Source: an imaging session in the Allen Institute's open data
# Two readouts, one answer: a patch of motor cortex that reuses the same bout of activity

In this session a mouse moved a water spout with the activity of 35 cells in its motor cortex, and partway through, the rule connecting the cells to the spout was replaced. Under the first rule the mouse was rewarded on 19 of 37 trials and was getting worse. Under the second it was rewarded on 67 trials in a row, starting with the very first.

It looks like sudden learning, but the cortex hardly changed what it did. Before the task and under both rules, the cells brightened together in bouts of a few seconds, with one or two neurons far above the rest. The second rule simply suited those bouts and set a lower bar. The flexible part was their timing. A bout that won water usually stopped within about a second, and under the easy rule most bouts came only after a wait of a few seconds, while the spout crept in on its own.

## The cells and the task

The cells lay 125 µm deep in primary motor cortex, in upper layer 2/3, and were imaged about 19 times a second in a five-month-old male mouse. They carried the red calcium indicator jRGECO1a under the Thy1 promoter, which labels mainly excitatory pyramidal neurons (PLoS One, 2018, PMC6181368). The mouse also had a genetic handle on its noradrenaline neurons, but nothing here measures them. The experimenter chose the 35 cells. Each signal includes light from the surrounding mesh of axons and dendrites, the neuropil.

Each trial opened with the spout withdrawing and, a third of a second later, a sound. Whenever a control signal computed from the cells exceeded a threshold, the spout stepped towards the mouth. If it covered 15 mm, or 22 steps, within 10 seconds, a lick released water. The signal then had to stay briefly below threshold before the next trial. After 2.4 minutes of recording with no task came a 7-minute block, a pause of under two minutes, and a 14-minute block.

In the better-known version of this task a single neuron drives the spout. Mice then raise that neuron's activity within minutes, while most of its neighbours change little (bioRxiv preprint, 2026, PMC12991118). Here the control signal was a weighted sum over the population, which I call the readout. Its weights were not saved, but they can be inferred, because chance flickers in each cell's brightness moved the control signal about 80 ms later. Replaying the recorded activity through the inferred readouts reproduces the outcome of 122 of the 124 completed trials.

## The population switches between quiet and a shared bout

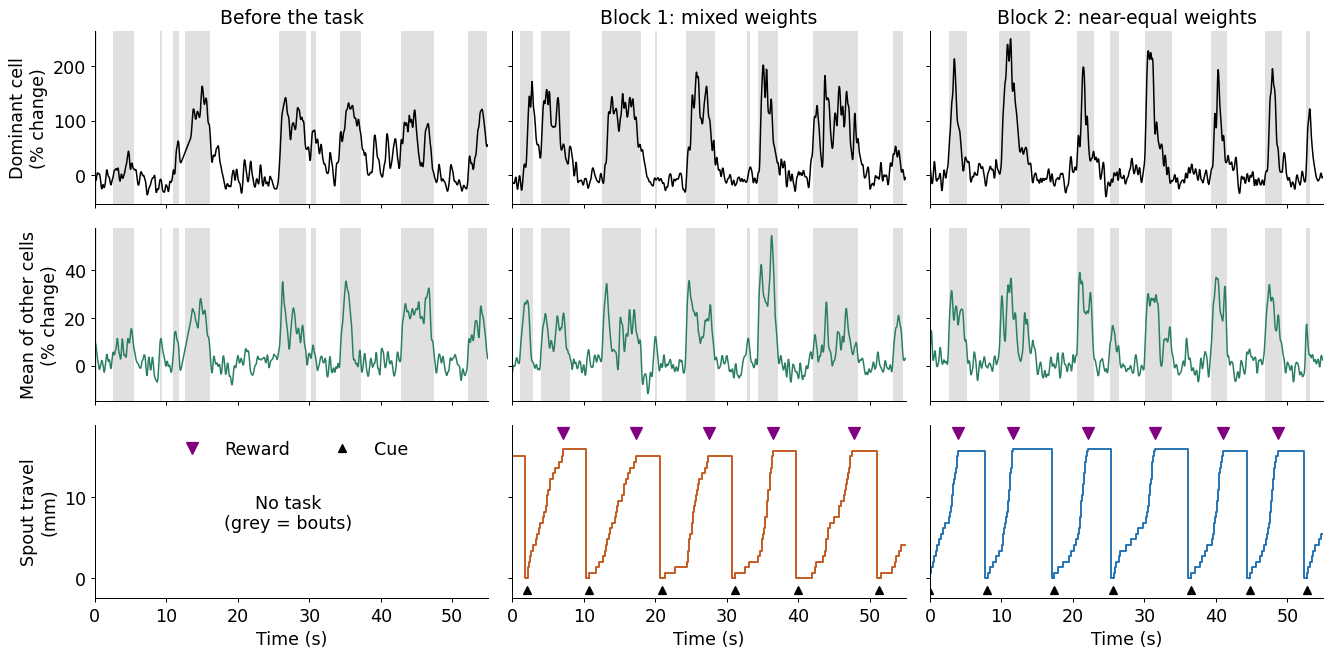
The figure shows 55 seconds from each period, with bouts shaded. A bout is a stretch in which the population's mean brightness stays more than about 6% above rest. Large bouts, those peaking above about 20%, reached a plateau within half a second and held it.

The task did not create this state or make it more common. Bouts came 9.4 times a minute before the task, 8.1 times in block 1 and 8.3 times in block 2. They filled 38%, 39% and 34% of the time, and their median lengths were 2.2, 2.5 and 2.4 seconds. During the task all 35 cells brightened in large bouts. One pattern accounted for 65% of the population's variance in block 1 and 73% in block 2, once measurement noise is set aside. Bouts supplied 79% and 67% of the spout's steps.

A bout is probably the cortical side of a body movement or a surge of arousal. Movement-related activity is widespread in the mouse brain and is strong in motor regions (Nature Neuroscience, 2025, PMC12779545). The brain did shift slightly more during bouts: 0.65 against 0.46 µm between samples a second apart in block 1, and 1.14 against 0.88 µm in block 2. Sideways slippage of the image is an unlikely source of the signal itself. It explained at most about a fifth of the population's fluctuation, and bouts were nearly as bright when the image was steady. Movement in depth, and the movements of the body, could not be checked.

## One neuron dominates, and most rarely burst

The shared rise hides great inequality. During large bouts the median cell brightened by 13% in block 1 and 17% in block 2. One neuron brightened by 98% and 92%, and joined more than nine in ten large bouts. It was already prominent before the task, when it and a second cell each rose by about 70%. Its signal trailed the others by about a tenth of a second, which may only reflect the slow build-up of calcium in a cell body.

The other 34 cells seldom produced a clear transient of their own, meaning one that stood five times the noise above the shared signal. There were 299 such events in 21 minutes. A typical one doubled the cell's brightness and lasted 0.7 seconds at half height, so these were probably bursts of spikes; single spikes would be missed. Five cells produced 56% of the events, the median cell produced three, and seven produced none. Cells that burst often in block 1 also did so in block 2 (rank correlation 0.71). Of all these events, 86% fell within bouts, which took up little more than a third of the time.

The seven cells with no bursts still brightened by 11 to 14% during bouts, nearly as much as the median cell. Much of the apparent unanimity may therefore be neuropil. The likely picture is a broad wave of input that lights up the whole mesh, drives one or two neurons hard almost every time, and occasionally tips a few others into bursting. The spout responded to all of this light, whatever its source.

## New weights and a lower bar explain the jump in success

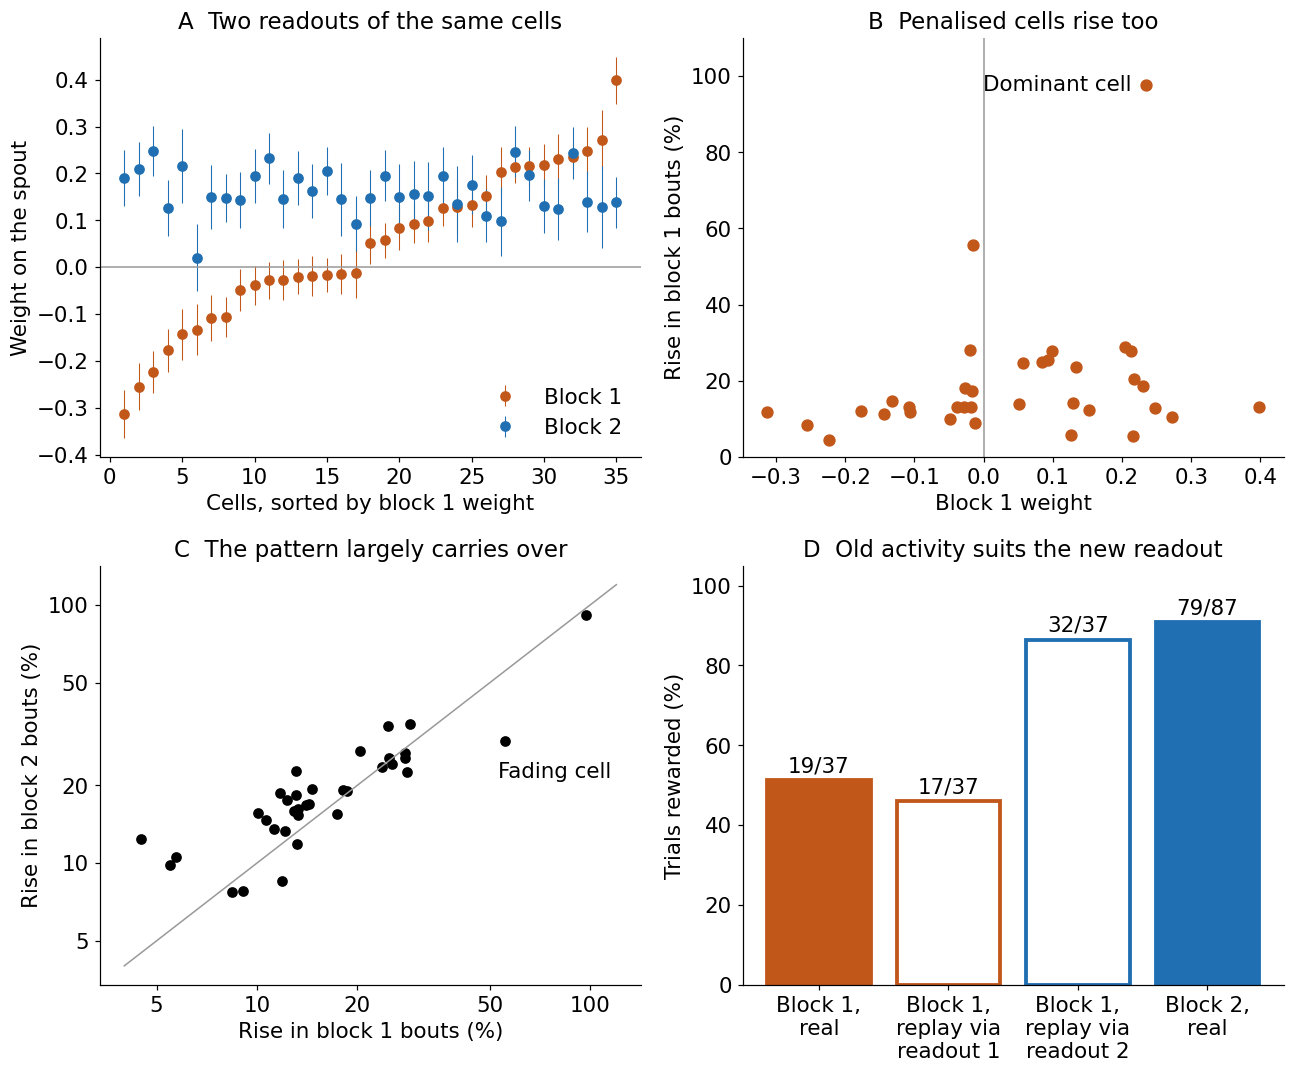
The two readouts asked for very different things (panel A). In block 1, 18 cells clearly pushed the spout forward, nine held it back, and eight had no detectable weight. In block 2 nearly every cell pushed, with similar strength, so the readout was close to a plain average. On a scale where 1 means the same direction across cells and 0 means perpendicular, the two readouts scored 0.20 with each other. The bout pattern of block 1 scored 0.35 with its own readout and 0.77 with the one still to come.

Under the first readout, a bout partly cancelled itself and barely lifted the signal to threshold. The dominant neuron had only the fourth largest weight, yet it supplied 47% of the net push. With that neuron held quiet in a replay, block 1 falls from 17 rewarded trials to none. The margin was thin, however: losing the next most helpful cell halves the score, and the dominant neuron alone wins nothing. In block 2 it supplied 18% of the push, and its removal costs at most one trial out of 79.

The second readout also had a more forgiving threshold. Bouts drove the spout at 8.9 steps a second, up from 3.8. Between bouts it crept forward at 1.8 steps a second, up from 0.6, as noise and small fluctuations crossed the threshold. Early in block 2, a replay made only of quiet moments wins more than half the trials, although it takes about nine seconds where the mouse took four.

When the activity of block 1 is replayed through the second readout, at the resting brightness of block 2, it earns 32 of 37 rewards, or 86% (panel D). The mouse's real score in block 2 was 79 of 87, or 91%. Activity produced before the mouse had met the new rule that day was already good enough for it. The threshold mattered about as much as the weights: either change alone lifts the replay to between 25 and 32 rewards.

## The pattern did not bend towards the weights

Block 1 rewarded the cortex for raising some cells and sparing others. There is no sign that it learned to do so. The nine penalised cells all brightened during bouts, by a median of 12% (panel B). The match between the bout pattern and the first readout was 0.36 in a short sample before the task. It was 0.34, 0.38 and 0.34 across early, middle and late block 1. It was still 0.36 in block 2, when that readout no longer mattered.

Cells largely kept their rank from one block to the next (panel C; rank correlation 0.87). The changes that did occur bore no relation to the weight a cell had carried in block 1 (rank correlation 0.06).

Two results qualify this stability. The bout was a little more evenly spread in block 2, which raised its match to the second readout from 0.77 to 0.83. That shift was present in the first few minutes and did not grow. Also, the second most responsive cell faded, from a rise of just over 50% in block 1 to 20% by the end of block 2. Its resting brightness fell too, and the image drifted about 3 µm, so it may just have slipped out of focus.

In monkeys, motor cortex adapts within a session to readouts that use its existing patterns of co-activity, but needs days to produce new patterns (Sadtler and colleagues, 2014, and Oby and colleagues, 2019, as summarised in PMC7864452). This session fits that account, perhaps because common input ties the cells together. It is a weak test, however. Seven minutes and 19 rewards offer little to learn from, and shared neuropil would make any pattern look more rigid than it is.

## Bouts stop when the reward arrives

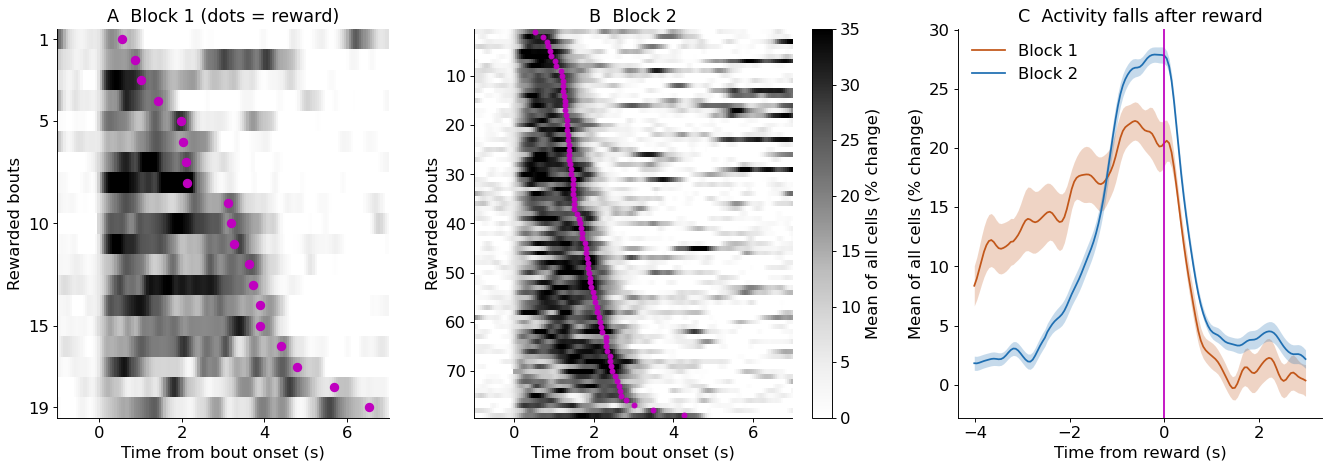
In panels A and B each row is a rewarded bout, sorted by how long the water took to arrive. The dark band of activity usually ends just after the reward, whether that came one second into the bout or six. Rewarded bouts lasted a median of 4.1 seconds under the hard readout and 2.8 under the easy one, partly because the hard one paid mainly for long bouts. About three in five large bouts in block 1 gave out unrewarded, after a median of 2.4 seconds, the same length as before the task.

All 98 rewards fell inside bouts, which is expected because bouts move the spout. The prompt ending is more informative. In block 1, 18 of 19 rewarded bouts ended within 1.2 seconds of the water. Only about a third of equally old, still active bouts that had not been rewarded ended as soon. For the younger bouts of block 2 the figure was 72%, against 22% for unrewarded block 1 bouts of matching age. Within each block, the odds of a bout ending at any moment rose about fivefold after reward, allowing for its age.

The population signal fell to half within about 0.5 seconds of reward in both blocks (panel C). Because the indicator takes time to fade, the underlying activity must have dropped sooner. Drinking did not sustain it. In the second half-second after reward in block 2, the mouse was still licking 4.6 times a second while activity had fallen to 28% of its plateau. Bouts began a median of 1.35 seconds before the tongue first touched the spout, but licks at a spout still out of reach went unrecorded.

The bout may be an effort that is dropped once it succeeds. The stop signal could be the water, the halt of the spout, or the switch from reaching to drinking, and the rig's demand for quiet between trials may have trained the habit. For the dominant neuron, water was not the first signal. In block 2 it began to fade around the tongue's first touch, 0.3 seconds earlier, and had lost about a quarter of its rise by the reward while the others held steady.

## Under the easy rule, bouts came at once or after a wait

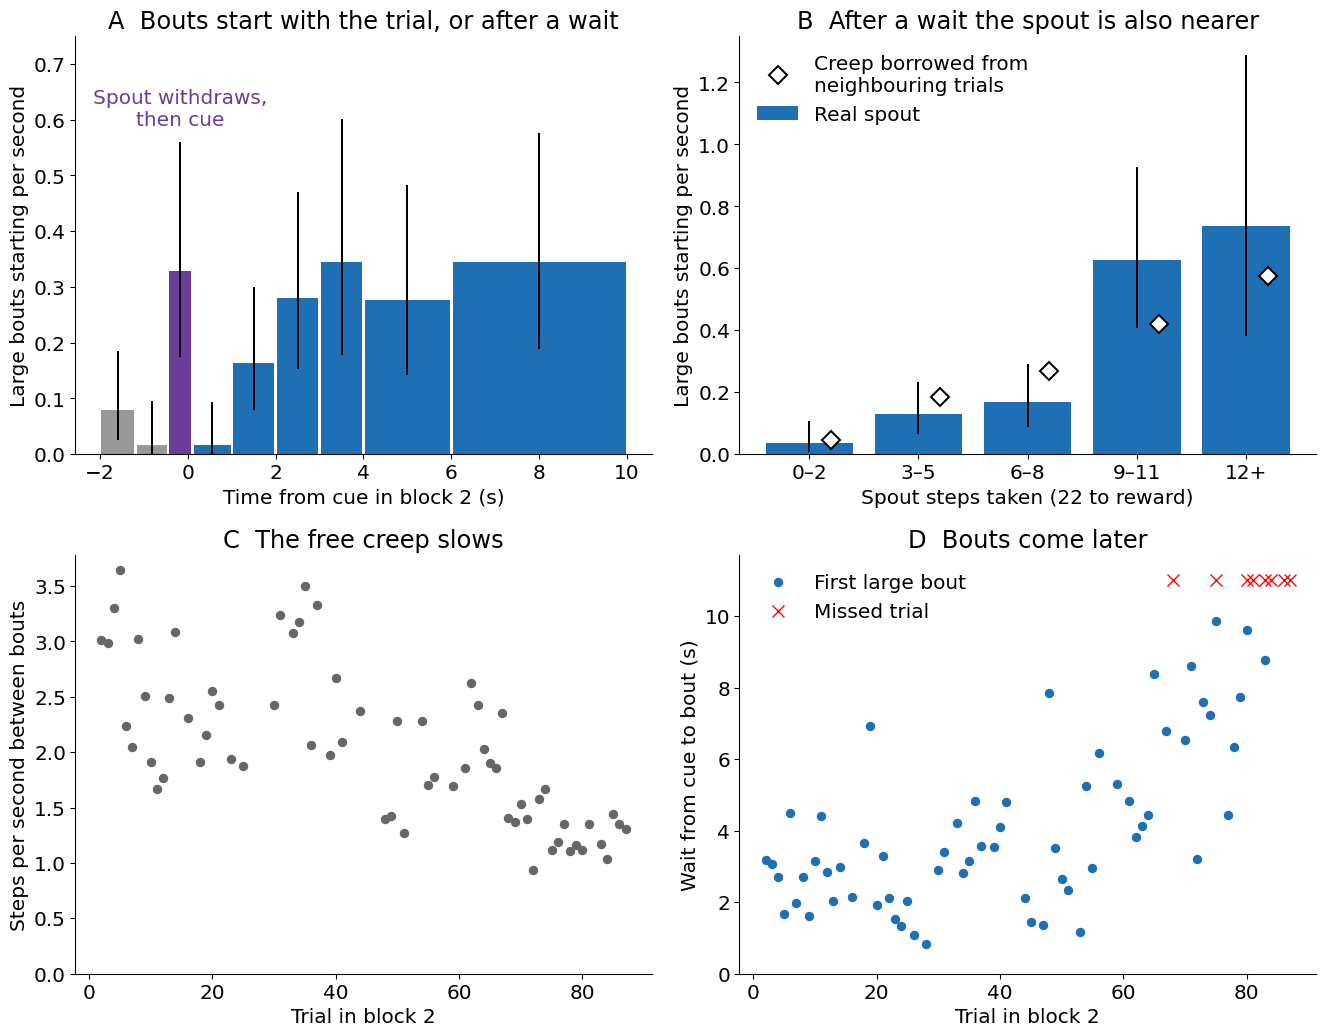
In block 1, bouts were about as common outside the response period as inside it, filling 37% and 40% of the time. In block 2 they had two preferred moments (panel A). In 13 trials a large bout began as the spout withdrew, mostly just ahead of the sound, and 12 of these won the water. The sound itself was a poor trigger. In 64 trials that began without a large bout and went on to have one, the median wait was 3.4 seconds, and hardly any began in the first second.

During the wait the spout crept closer (panel B). While it had taken fewer than nine steps, large bouts began at a rate of 0.12 per second. Once it had taken nine or more, about 6 mm of the 15, the rate was 0.69 per second. I chose that boundary after seeing the data, and about two in five first bouts came before it.

This does not show that the cortex was responding to the spout, because position and elapsed time rise together. Creep borrowed from neighbouring trials gives much of the same contrast, 0.16 against 0.47 per second, and time since the cue predicts onset about as well as position once the block's gradual slowing is allowed for. Block 1 showed no position effect, although its spout seldom crept that far before a bout.

The mouse may simply have paused between attempts. My guess is that it also sensed the approaching spout and began to reach or brace for it. In the published version of the task, a pole on the spout lets the whiskers feel its approach (PMC12991118). If the same held here, part of the loop ran backwards: noise moved the spout, the spout roused the cortex, and the resulting bout pulled the spout the rest of the way.

## Both blocks ran down as bouts thinned and the signal dimmed

Neither block showed a learning curve. In block 1, successive thirds brought 11 of 13, 6 of 13 and 2 of 11 rewards. Large bouts thinned from 9.0 to 5.6 to 4.2 a minute, while their height held up and their median length grew from 2.4 to 4.5 seconds. The mouse seems to have made fewer, longer attempts.

At 5.7 minutes into the block, all the signals dropped abruptly by an average of 18%. Bright and dim cells lost the same absolute amount, which points to a change in background light or the detector rather than in the neurons. The drop cost the control signal about half the push of a bout. It came after the decline had begun, however, and restoring the early brightness in a replay brings the score only to 21 of 37.

In block 2, resting brightness fell by 3.5% from the first quarter to the last, whether through bleaching, drift or quieter cells. Because the resting signal sat so near threshold, the free creep of the spout nearly halved, from about 2.5 to 1.3 steps a second (panel C above). The median wait for the first bout grew from 3.1 to 7.5 seconds (panel D), and all eight misses fell in the last 20 trials. Restoring the early brightness in a replay lifts the last quarter from 13 to 19 rewards out of 21, since that much creep can finish a trial unaided.

A cortex that waited for the spout would be slowed in this way by a slower spout, but so would the cortex of a mouse losing interest. Large bouts thinned from about eight to four a minute, much as in block 1. Late ones began with the spout closer, 11.5 steps against 8, and were about 15% smaller. The water valve's opening time had been raised by half midway through the block and was double for the last 12 trials, so the mouse may have been nearly sated.

## What this session adds

In this one mouse, on one day, the recorded patch of layer 2/3 offered essentially one control signal: a shared bout with a largely stable ranking of cells and one dominant neuron. It ended within about a second of success, while its composition did not follow the weights over 21 minutes. Success depended mostly on how well the readout and its threshold suited that bout. Whether earlier training had made the dominant neuron so strong, and which movement went with the bouts, this recording cannot say.

